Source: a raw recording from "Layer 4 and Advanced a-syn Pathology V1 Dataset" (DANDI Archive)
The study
Alpha-synuclein preformed fibrils, which seed Lewy-like aggregates, were injected into mouse primary visual cortex (V1), and neuronal calcium was imaged there in live mice, in layer 4 at 3-6 months and, in Thy1-jRGECO1a mice, at 11-13 months.

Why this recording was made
It is one of many in the collection, not chosen for what it shows. Mouse Thy1-jRGECO1a 1181 was imaged 13 months after injection; the file does not say whether it received fibrils or was a control. The run is labelled DG, read as drifting gratings; stimulus times are not stored. Two-photon imaging of jRGECO1a, a red calcium indicator in excitatory neurons that brightens when they fire; it does not label aggregates. Left: fluorescence, fixed contrast. Right: same field, dF/F above each pixel's 30th percentile in this clip, black 0% to white +35%; fine speckle is noise and embossed edges are tissue motion. The clip is 150 frames, 0 to 59.6 s, about 0.4 s apart, each averaging 4 raw frames (10 Hz), with rigid alignment and smoothing in time and space, so brief events are blurred. It covers raw frames 268-867 of 1500. Scale not recorded; the picture may be rotated or mirrored.

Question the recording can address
Which cells or areas, if any, change in fluorescence during the run, when, and can this be told from noise and tissue motion?

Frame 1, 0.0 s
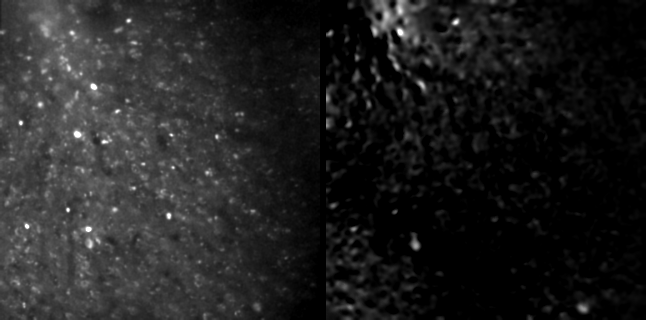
The excitatory neurons of this mouse's V1 carry jRGECO1a. When such a cell fires, calcium enters through voltage-gated channels and the sensor brightens within tens of milliseconds, then fades over roughly a second as calcium is pumped out. In healthy V1, drifting gratings drive sparse subsets of neurons tuned to orientation and direction. Seeded alpha-synuclein could disturb that activity by damaging synapses or altering excitability, but this animal's treatment is unknown, and aggregates are not labelled.

The population looks mostly quiet as the clip opens, already partway through the run. Many cells and small profiles hold resting fluorescence, yet few rise above their own baseline. The clearest exception is a teardrop-shaped profile with a short stalk, plausibly a soma with the base of a dendrite, raised as a compact unit; a second compact spot near the field's edge is also elevated. Both could be calcium signals, though one frame cannot show a rise or decay. The intensely bright puncta that stay dark in dF/F are probably stable deposits, such as sensor held in lysosomes or age-related lipofuscin, rather than firing cells. The streaked signal around the hazy bright corner follows tissue edges, so displacement explains it better than activity.

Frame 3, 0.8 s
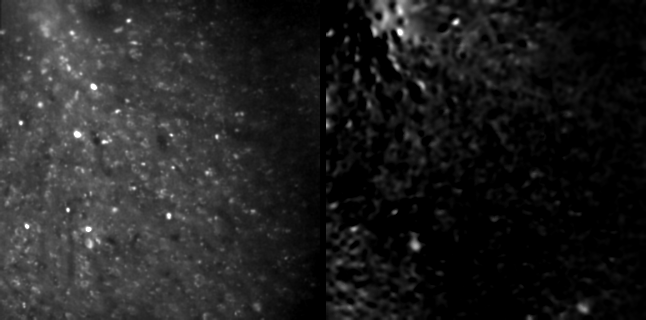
No neuron visibly starts or stops a calcium response over these 0.8 s. The teardrop profile and the compact spot near the edge both stay raised at nearly constant levels, within the frame-to-frame flicker. In other preparations jRGECO1a signal from one brief burst falls substantially within about a second, so a nearly level signal would suit continued firing that keeps calcium entering. Temporal smoothing also stretches short events, and a small lasting shift in focus could hold a profile above its baseline just as well. Persistence therefore does not settle which it is; a clear fall while neighbouring tissue stays put would favour calcium.

The streaks beside the hazy corner persist in the same places, consistent with tissue held slightly away from its usual position. The faint mesh elsewhere reshuffles without any cell-shaped rise, so it gives no evidence of a coordinated population or neuropil response.

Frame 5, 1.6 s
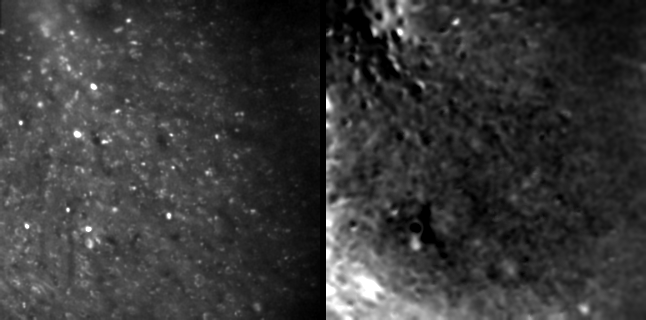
A broad signal rises across the V1 neuropil, the mesh of dendrites and axons between the cell bodies. It is already about half its height at 1.2 s and by 1.6 s reaches roughly 18% above rest near the lower-left corner, spreading more faintly over most of the field. The likeliest cause is many neurites taking up calcium together, as in visual drive or arousal, but stimulus times are unknown. The smooth rise lacks the paired light and dark edges of sideways displacement, although a few puncta now show them, so some motion accompanies it. The resting fine structure of the tissue also keeps its pattern and contrast at the peak, which a large focus shift should blur or replace. A smaller shift remains possible, especially at the edge-weighted maximum.

The bright punctum above the teardrop stays dark in dF/F, which fits a calcium-insensitive deposit and argues against uniformly stronger illumination unless its pixels are saturated. The teardrop barely changes beyond its surroundings, so it is not joining this rise strongly. Its "stalk" now meets that punctum's rim, weakening my dendrite reading.

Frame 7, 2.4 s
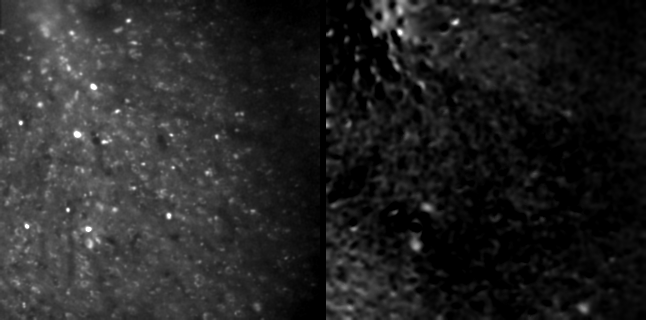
The broad V1 neuropil signal subsides: it weakens in place by 2.0 s and is nearly gone by 2.4 s, including at its lower-left maximum. It falls by half in about 0.5 s, a rate that smoothing largely sets, so it is compatible with calcium clearance; in V1 of other, anaesthetised Thy1-jRGECO1a mice the sensor fell by half in under 0.2 s (PMC6181368). The paired edges on several nearby puncta weaken as the signal falls, so some tissue movement ended with it, but the resting pattern of cells and puncta scarcely changed between peak and fall. Shared calcium entry therefore remains the better reading, with a slight focus shift not excluded.

The teardrop and the compact spot near the field's edge stay raised throughout, so their elevation is separable from the neuropil event.

A new compact profile, up and to the right of the stable punctum, has been climbing since about 1.2 s and becomes conspicuous between 2.0 and 2.4 s. It keeps brightening while the neuropil falls, so it does not follow the broad signal. It stands where the upper end of a branching, below-baseline zone lay, and much of that zone's contrast has gone. A neuron or process may have begun firing, but a profile moving into the plane could look the same; its decay would help separate these.

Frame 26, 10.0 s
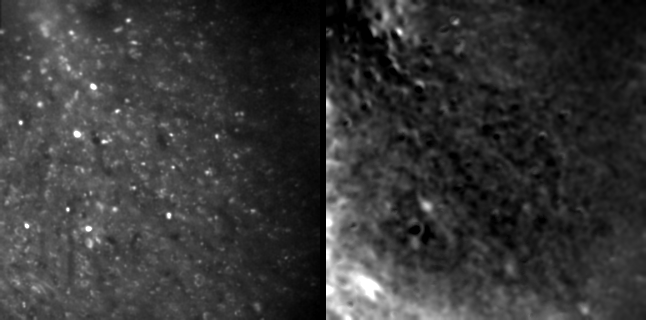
One neuron, or a thick process, gives the largest compact calcium candidate so far. The profile that appeared at 2.4 s is near its peak by 3.6 s, holds through 4.8 s at about 50% above its later baseline, then fades in place to a little under half that by 8.8 s without returning to rest. The teardrop and nearby small profiles barely change meanwhile, so local calcium entry explains it better than a shared focus shift. Losing half the signal takes about four seconds, far longer than jRGECO1a needs after brief firing, which suggests firing that tapers off or slow calcium clearance; a gradual local shift remains less likely.

The teardrop then dips abruptly at 9.2 s, when the tissue jumps slightly sideways and before the neuropil brightens. A second broad rise follows from 9.6 s and peaks at 10.0 s with the same lower-left maximum. The dimmed small profiles and the dark zones beside the stable punctum therefore report the jump, not necessarily the rise. Because the tissue's resting pattern persists and the same edge streaks return, neuropil calcium is a good explanation for the broad signal, perhaps during arousal or locomotion that also moved the brain.

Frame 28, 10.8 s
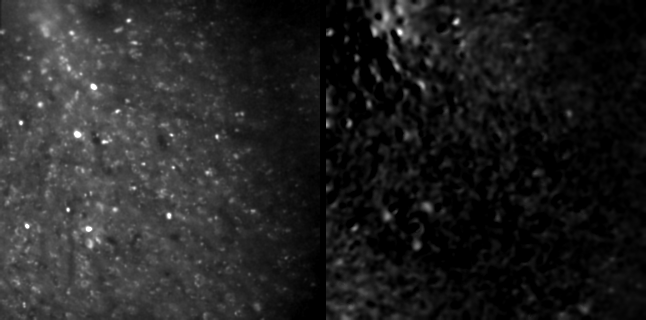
The broad V1 signal collapses, most sharply near the lower-left edge, and by 10.8 s much of the field sits at or below its baseline. Calcium clearance could dim jRGECO1a this quickly. The teardrop recovers its compact elevation as the neuropil falls, but it had dipped before the broad rise began, when the tissue jumped sideways, and it recovers as the tissue slides back. Its opposite change therefore tracks displacement and does not tell against neuropil calcium. Stronger paired edges beside the hazy corner show that some displacement persists there.

The profile up and to the right of the stable punctum, still only partly faded at 8.8 s, gained at 10.0 s little more than its surroundings did, and it loses that gain by 10.8 s while changing from a tailed to a rounder shape. It has probably not fired again; its slow fade continues beneath the broad signal.

To the left of the stable punctum a small profile emerges at 10.4-10.8 s as the neuropil falls, the possible start of a local calcium response.

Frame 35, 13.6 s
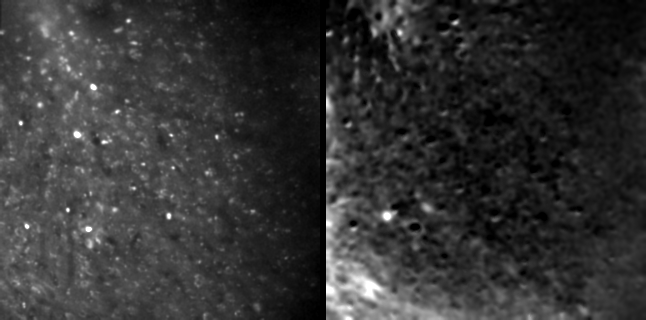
One neuron or process to the left of the stable punctum now gives a good candidate calcium rise. This small profile, already faint at 10.8 s, brightens in place until about 12.4 s and stays near 44% above its baseline through 13.6 s. Most of the surrounding neuropil is near or below baseline during the climb, and the profile up and to the right holds steady, so a field-wide shift explains it poorly. A plateau of over a second suits repeated firing that keeps calcium entering, though no decay has yet been seen. The teardrop fades over the same interval, so slow local movement in depth remains possible.

A third broad rise starts by 13.2 s and strengthens by 13.6 s, again strongest near the lower-left edge. Dark zones beside several puncta deepen with it and fit a small sideways displacement. The broad component keeps the same shape as before, its edge streaks reappear in place, and the resting cells and puncta keep their contrast. The same neurites taking up calcium again would explain that repeat better than a large change in depth, though a small one could accompany it. The small profile had already peaked, making its rise separable from this later event.

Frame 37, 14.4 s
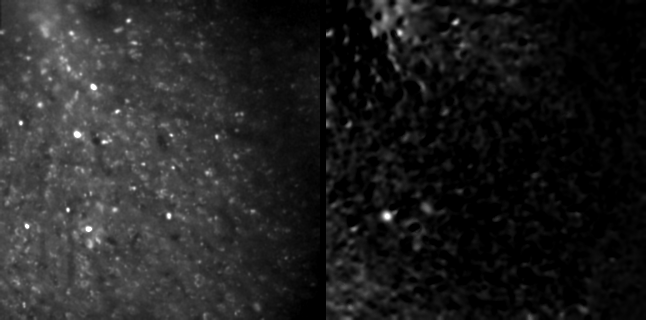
The third broad V1 signal ends: it weakens by 14.0 s, then drops further, leaving most neuropil at or below baseline by 14.4 s. Calcium clearance is compatible with this, since smoothing hides the shape of so short a decay and the earlier broad signals fell at nearly the same rate. The dark streaks beside the hazy corner spread as it ends, while nearby neuropil toward the field's interior stays slightly raised. That shows local displacement, but the tissue has moved only slightly sideways during the fall, so movement is not needed to explain the drop.

The neuron or process to the left of the stable punctum stays bright through this collapse, so its signal is not simply part of the broad event. It has now been high for about 2.4 s, longer than one brief jRGECO1a burst would normally last, which suits continued firing. A dark patch beside it keeps local displacement possible, and no decay has been seen. The profile up and to the right dims slightly, while the teardrop stays faint and shows no new response.

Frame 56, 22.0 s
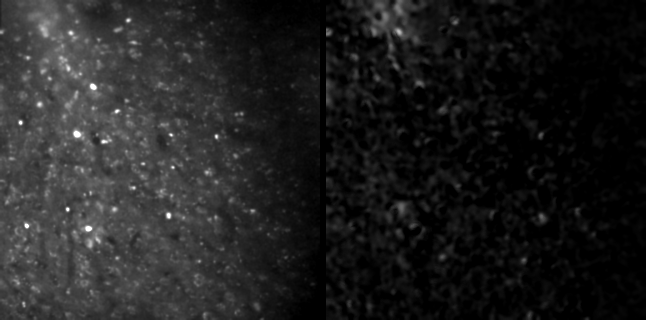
The neuron or process to the left of the stable punctum now shows the missing decay. Its signal sags by about a quarter at 15.2-15.6 s, recovers at 16.4-16.8 s, then halves by 18.8 s and leaves only a faint tail by 19.6-20 s. It was above half its peak for roughly 8 s. The sag and recovery occur while the neuropil stays near or below baseline, so they are not borrowed from a broad rise. Two phases of firing, then calcium clearance, would explain this; a slow local focus shift could still contribute, because the tissue jumps sideways near 14.8 s, just before the sag.

An irregular, short-armed halo forms around the stable punctum by 16.8 s, is brightest on the punctum's right flank at 17.6 s and largely fades by 19.6 s. It may be calcium in a soma holding the deposit, or in neighbouring processes, but defocus of so bright a punctum could also raise its rim while leaving its centre dark.

A fourth broad rise starts by 17.2 s, peaks at 18.0 s and is already falling at 18.4 s, with the same lower-left maximum and edge streaks, again suggesting neuropil calcium with slight movement. By 22.0 s a different faint patch, up and to the left of the punctum, briefly brightens.

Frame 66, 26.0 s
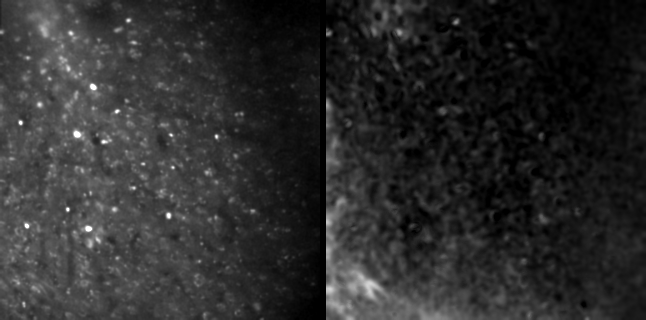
One neuron or process on the lower-right flank of the stable punctum gives a short, strong signal. It is absent at 24.0 s, bright at 24.8 s, slightly dimmer at 25.2 s and mostly gone by 26.0 s. It lies beside the earlier teardrop rather than on it, where the halo was brightest at 17.6 s. It peaks before the broad rise and keeps its size when the small sideways drift of the tissue is allowed for, so a brief burst with calcium entry is a good explanation. Small profiles nearby do gain bright and dark flanks at 24.8 s, and a local change in depth remains possible.

A fifth broad rise starts by 25.2 s, peaks at 25.6 s and is already weakening at 26.0 s. It is again greatest near the lower-left edge, where it forms the same branched streaks. Meanwhile the hazy corner loses some of its dF/F elevation as the tissue slides back sideways. The repeated streaks in tissue that keeps its resting pattern suit neurites taking up calcium together, with slight movement alongside. The faint patch seen at 22.0 s was much weaker by 22.8 s, so it was a brief signal and gives no evidence of sustained firing.

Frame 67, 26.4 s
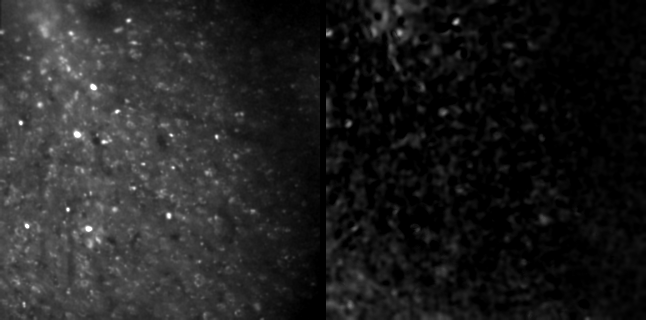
The fifth broad V1 signal completes its fall. It has been weakening since 25.6 s, and between 26.0 and 26.4 s neuropil across much of the field drops to or below baseline while the branched streaks near the lower-left edge shrink to a faint residue. The whole decline takes about a second after smoothing, compatible with calcium leaving many neurites after brief activity.

Some movement accompanies it. The hazy corner regains its streaked elevation, and the faint bright rim of the stable punctum switches from its upper-left to its lower-right side, as a small sideways shift would produce. That shift explains the rims, but it does not by itself explain a smooth signal fading over a large part of the field.

No neuron gives a convincing new response. A faint elongated patch emerges in the interior, and two small puncta near the left edge look brighter, but all coincide with the shift. The profile on the punctum's lower-right flank fades on without returning.

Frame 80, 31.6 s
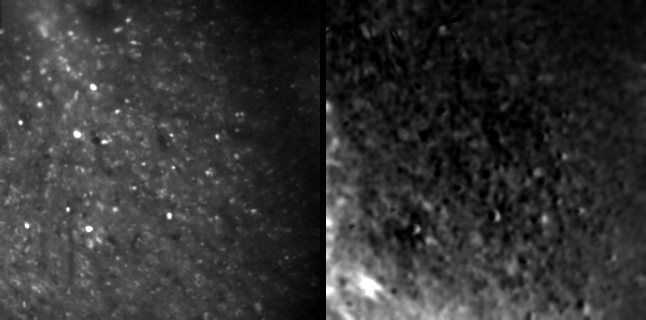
One neuron or process on the lower-right flank of the stable punctum gives a brief candidate calcium signal. It is absent at 28.8 s, peaks at 29.6 s, is still compact and soft-edged at 30.0 s, and is only a faint elongated residue by 30.8 s. It occupies the same place as the 24.8 s signal and has nearly the same duration, so the same process may have fired twice. The flank was dark at 27.2-28.8 s although the tissue lay in almost the same sideways position as at 24.8 s, so sideways displacement explains neither signal; a local depth shift remains possible.

The V1 neuropil is mostly below baseline at 27.2 and 28.0 s, rises weakly across the lower interior by 30.8 s, then brightens abruptly at 31.6 s. This sixth broad rise matches the earlier ones in place and strength. Bright-dark flanks return on puncta as the tissue shifts slightly sideways, and the hazy corner has lost its elevation, so movement accompanies it. The cells and puncta otherwise keep their pattern, which leaves neuropil calcium a good explanation for the smooth broad component.

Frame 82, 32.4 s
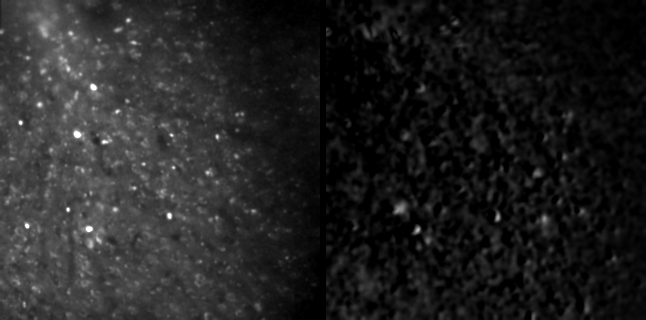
The sixth broad V1 signal subsides over about 0.8 s: the lower-left maximum is already much weaker at 32.0 s, and by 32.4 s nearly all the neuropil is at or below baseline. This repeats the earlier falls and suits calcium clearance after a brief shared event. The tissue is still displaced sideways, because the stable punctum and another bright punctum toward the interior keep one-sided rims; since the broad signal falls while those rims stay, sideways displacement is not what made it.

One neuron or process up and to the left of the stable punctum brightens against this fall. It is a faint streak at 32.0 s and a broader, irregular patch by 32.4 s, in the same place as the brief patch at 22.0 s. Calcium entry during firing is plausible, since the patch grows while those two rims hold fairly steady, so a shared sideways shift explains it poorly. However, it adjoins a smaller bright punctum and appears just as the broad signal ends, so a local depth change remains possible. Its duration and decay will be more telling.

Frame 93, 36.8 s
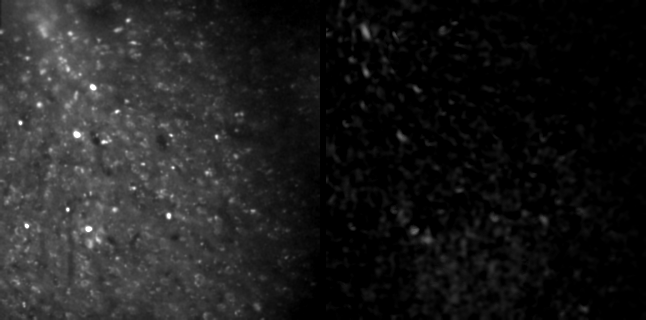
The neuron or process up and to the left of the stable punctum completes a candidate calcium transient. It broadens into a short-armed patch, peaks at about 25% above baseline near 32.8 s, stays bright through 34.0 s, dims from 34.4 s and is almost gone by 36.0 s. About three seconds above half its peak, followed by a fade in place, suits a train of spikes and then calcium clearance. It outlasts the smaller signal at the same place at 22.0 s, so one process may have responded twice. Its early phase is the better evidence, because its final fade overlaps a drop across the field and could include a depth change.

The V1 neuropil rises weakly and diffusely at 33.2-34.4 s, with a hazy patch near the left edge instead of the usual lower-left maximum. Several puncta show rounder halos instead of one-sided rims, so sideways displacement explains this less well; shared neuropil calcium or mild defocus could. By 36.8 s most neuropil is below baseline, but a faint regional glow persists below the stable punctum, toward the interior. It may be local activity or uneven tissue depth, since slanted rims return on puncta elsewhere.

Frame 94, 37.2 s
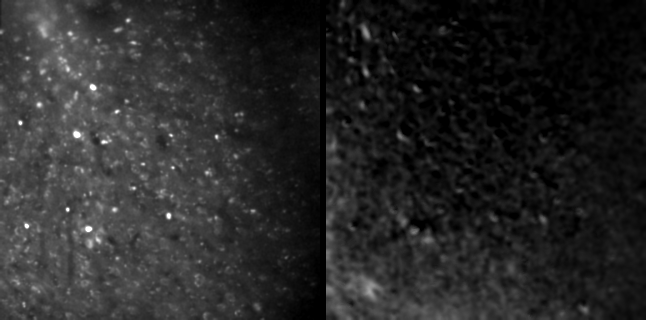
The broad V1 signal returns: neuropil that was mostly below baseline at 36.8 s brightens across the lower field by 37.2 s, with the usual streaked maximum near the lower-left edge, while the upper interior stays dark. Many dendrites and axons could take up calcium this fast. The same place and shape recur whichever way the tissue happens to lie, which suits a fixed set of neurites more than a chance displacement; a small depth change cannot be excluded. The lower-side rims on several puncta were already present and keep their direction, so a new sideways shift is not the main cause. The faint glow of 36.8 s may have been the start of this rise.

No neuron gives a convincing new response. The compact spot on the lower part of the stable punctum has a dark zone above and to its right, suggesting a displaced edge rather than firing. The triangular profile beside it was already raised and barely changes. A small patch up and to the left brightens slightly, but with its surroundings.

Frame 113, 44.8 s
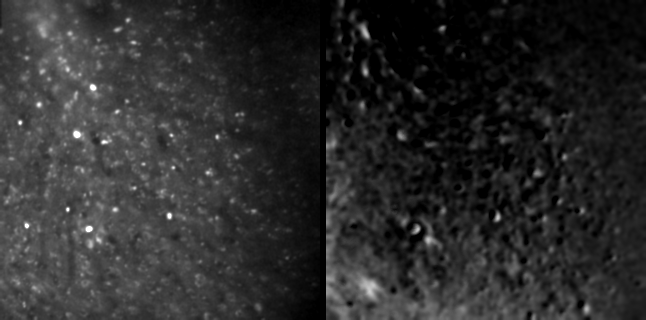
Two neurons or processes flanking the stable punctum give brief signals in turn. The first, a curved profile on its right side, is brightest at 38.0-38.4 s and only a faint tail by 39.6 s. It recurs where the 24.8 and 29.6 s signals appeared, though it overlaps the seventh broad rise, which peaks at 37.6 s with its usual lower-left maximum and is gone by 38.8 s. The second, to the punctum's upper left, is absent at 39.6 s, surges to about 50% above baseline by 40.4-40.8 s, halves within about half a second of 40.8 s and leaves a weak remnant by 42.4 s. During it, most neuropil is below baseline, and the rims on nearby puncta look much the same before, during and after. A burst of firing with calcium entry therefore explains it well, making it the best brief transient yet. Their different positions and times suggest separate cells or processes.

By 44.8 s the broad rise returns with its lower-left maximum. This time the tissue truly moves: the puncta's rims had already changed by 43.6 s, dark spots now appear across the mesh, and the fine pattern begins to alter. Neuropil calcium may rise with that movement. The bright crescent inside the stable punctum's dark ring fits displacement, not firing.

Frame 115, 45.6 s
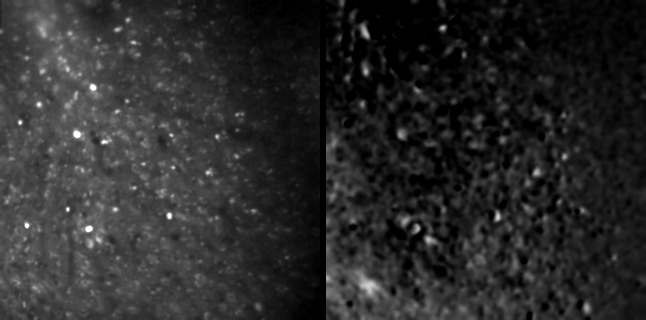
The broad V1 signal peaks at 45.2 s, strongest again near the lower-left edge, then drops across most of the field by 45.6 s, leaving a residue at that maximum. Calcium clearance could produce this fall, which repeats the earlier ones. Real movement accompanies it this time, since the fine pattern of cells and puncta is altered more than in any earlier broad rise, most of all near the hazy corner. The one-sided rims on several puncta and the crescent on the stable punctum barely change as the signal falls, so the tissue remains displaced and a new sideways shift does not explain the fall.

One neuron or process to the upper left of the stable punctum is faint at 44.8 s, brighter at 45.2 s and still bright at 45.6 s as the neuropil dims. It lies close to the profile that fired at 40.4-40.8 s, so it may be the same cell taking up calcium again. Its start overlaps the broad rise and a dark zone deepens beside it, making this weaker evidence until a decay is seen. The profile on the punctum's opposite side stays bright but loses its curved extension, probably with the surrounding fall.

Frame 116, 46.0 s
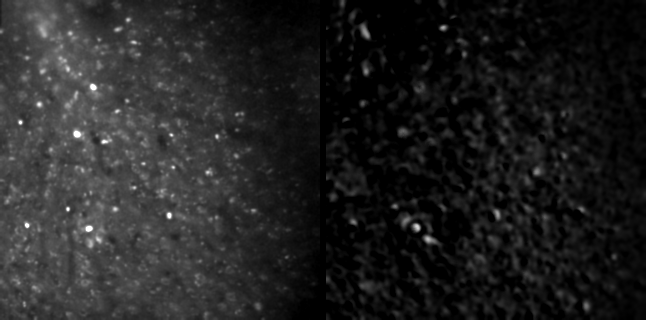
The broad V1 signal finishes collapsing: by 46.0 s most neuropil is at or below baseline, and the lower-left maximum is only a faint smear. The decline spans about 0.8 s from its peak, which calcium clearance could produce, and its rate does not by itself point to tissue returning in depth.

The stable punctum reports movement. Its crescent fills into a round bright centre within a dark ring, with a fainter partial ring outside, just as the tissue shifts back sideways. A bright deposit sliding to a centred position, perhaps with a change of focus, would look like this; a calcium burst confined to that centre is less likely.

The neuron or process to the upper left dims and narrows into an arc following that outer ring. My suggestion at 45.6 s that the same cell was firing again is therefore weaker, since the arc may be partly the punctum's halo. The triangular profile on the opposite side stays raised as the neuropil falls, so it is separable from the broad event, but its steadiness does not distinguish sustained firing from a lasting shift.

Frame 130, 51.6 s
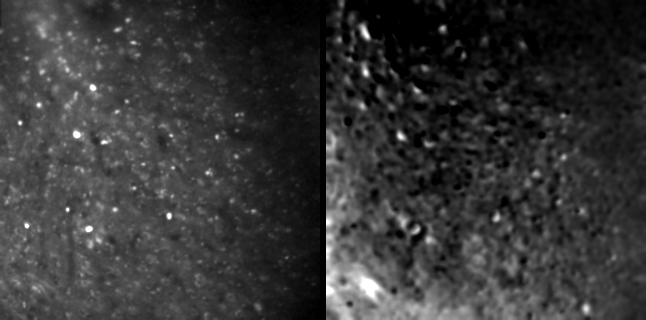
The broad V1 signal returns by 51.6 s after about five seconds in which most neuropil sat near or below baseline. It is again strongest near the lower-left edge, and a faint glow across the interior precedes it at 50.8 s, much as at 36.8 s. The tissue blurs most at 50.8 s, before the broad signal peaks, so movement and neuropil brightening overlap without keeping step. Several bright puncta turn dark in dF/F as the neuropil around them brightens, and on average puncta now lose a little contrast, so displacement contributes here. Neuropil calcium remains a good explanation for the smooth, familiar edge-weighted component.

One neuron or process to the upper left of the stable punctum brightens by 48.8 s, stays raised at 49.6 s and fades by 50.8 s, while surrounding neuropil remains low. It coincides in place with the 40.4-40.8 s response, so renewed firing is plausible. However, its rise accompanies a sideways jump of the tissue, and it forms part of a halo already present at 46.8 s, so displacement or defocus remains a strong rival. The triangular profile opposite stays raised throughout, with no clear decay to separate firing from a lasting shift.

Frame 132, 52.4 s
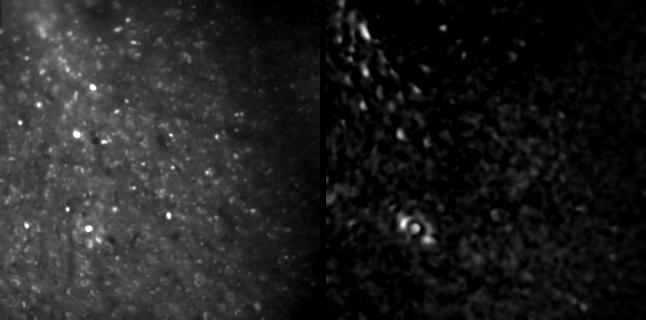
The broad V1 signal collapses again: the lower-left maximum is already much weaker at 52.0 s and gone by 52.4 s, when nearly all the neuropil sits at or below baseline. Calcium clearance could produce this repeated fall. Tissue also moves, because the stable punctum's crescent again fills into a round centre inside a dark ring, with a partial outer ring, as the tissue slides back sideways. A displaced bright deposit explains that better than firing, and it does not decide what caused the broad signal.

The neuron or process to the punctum's upper left brightens by 52.0 s as the neuropil falls and stays bright at 52.4 s, so it does not follow the broad signal. It sits where the 40.4-40.8 and 48.8 s signals were strongest and gains much more than the ring's opposite side, which favours renewed calcium entry in one process. Still, it lies on the outer ring, which becomes clearer as the centre fills, so halo may add to it and its decay is still to come. The triangular profile opposite stays raised and, now joined to the same ring, may also be partly halo.

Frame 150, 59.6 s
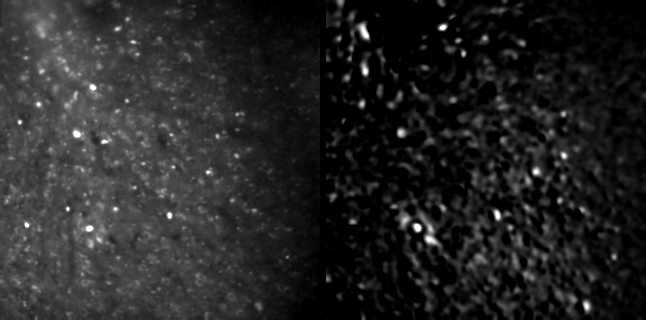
The V1 tissue undergoes its most widespread displacement by the end of the clip. A broad rise with the usual lower-left maximum returns by 57.2 s and peaks at 57.6 s. At 58.4 s, as that signal falls, cells and puncta smear along one diagonal in the fluorescence itself, while bright-dark mottling spreads across the field. The smear sharpens by 59.6 s, but the mottling remains and several interior puncta now look strongly raised, so the tissue has probably settled slightly off position. The mottling and raised puncta are movement rather than a sudden population response; the smooth rise before the smear may still include neuropil calcium.

Before that, the upper-left profile fades from its 52.4 s level by about 53 s, a decay that suits a short burst. Another neuron or process, to the left of the stable punctum and slightly below that spot, then gives a candidate calcium signal. An irregular patch, faint at 54.8 s, peaks near 55.6 s, is still bright at 56.0 s and gone by 57.2 s. It spreads beyond the halo while the punctum's centre changes little and most neuropil stays low, which suits a short train of firing; local defocus remains possible. The triangular profile opposite persists, without a decay to identify it as firing.

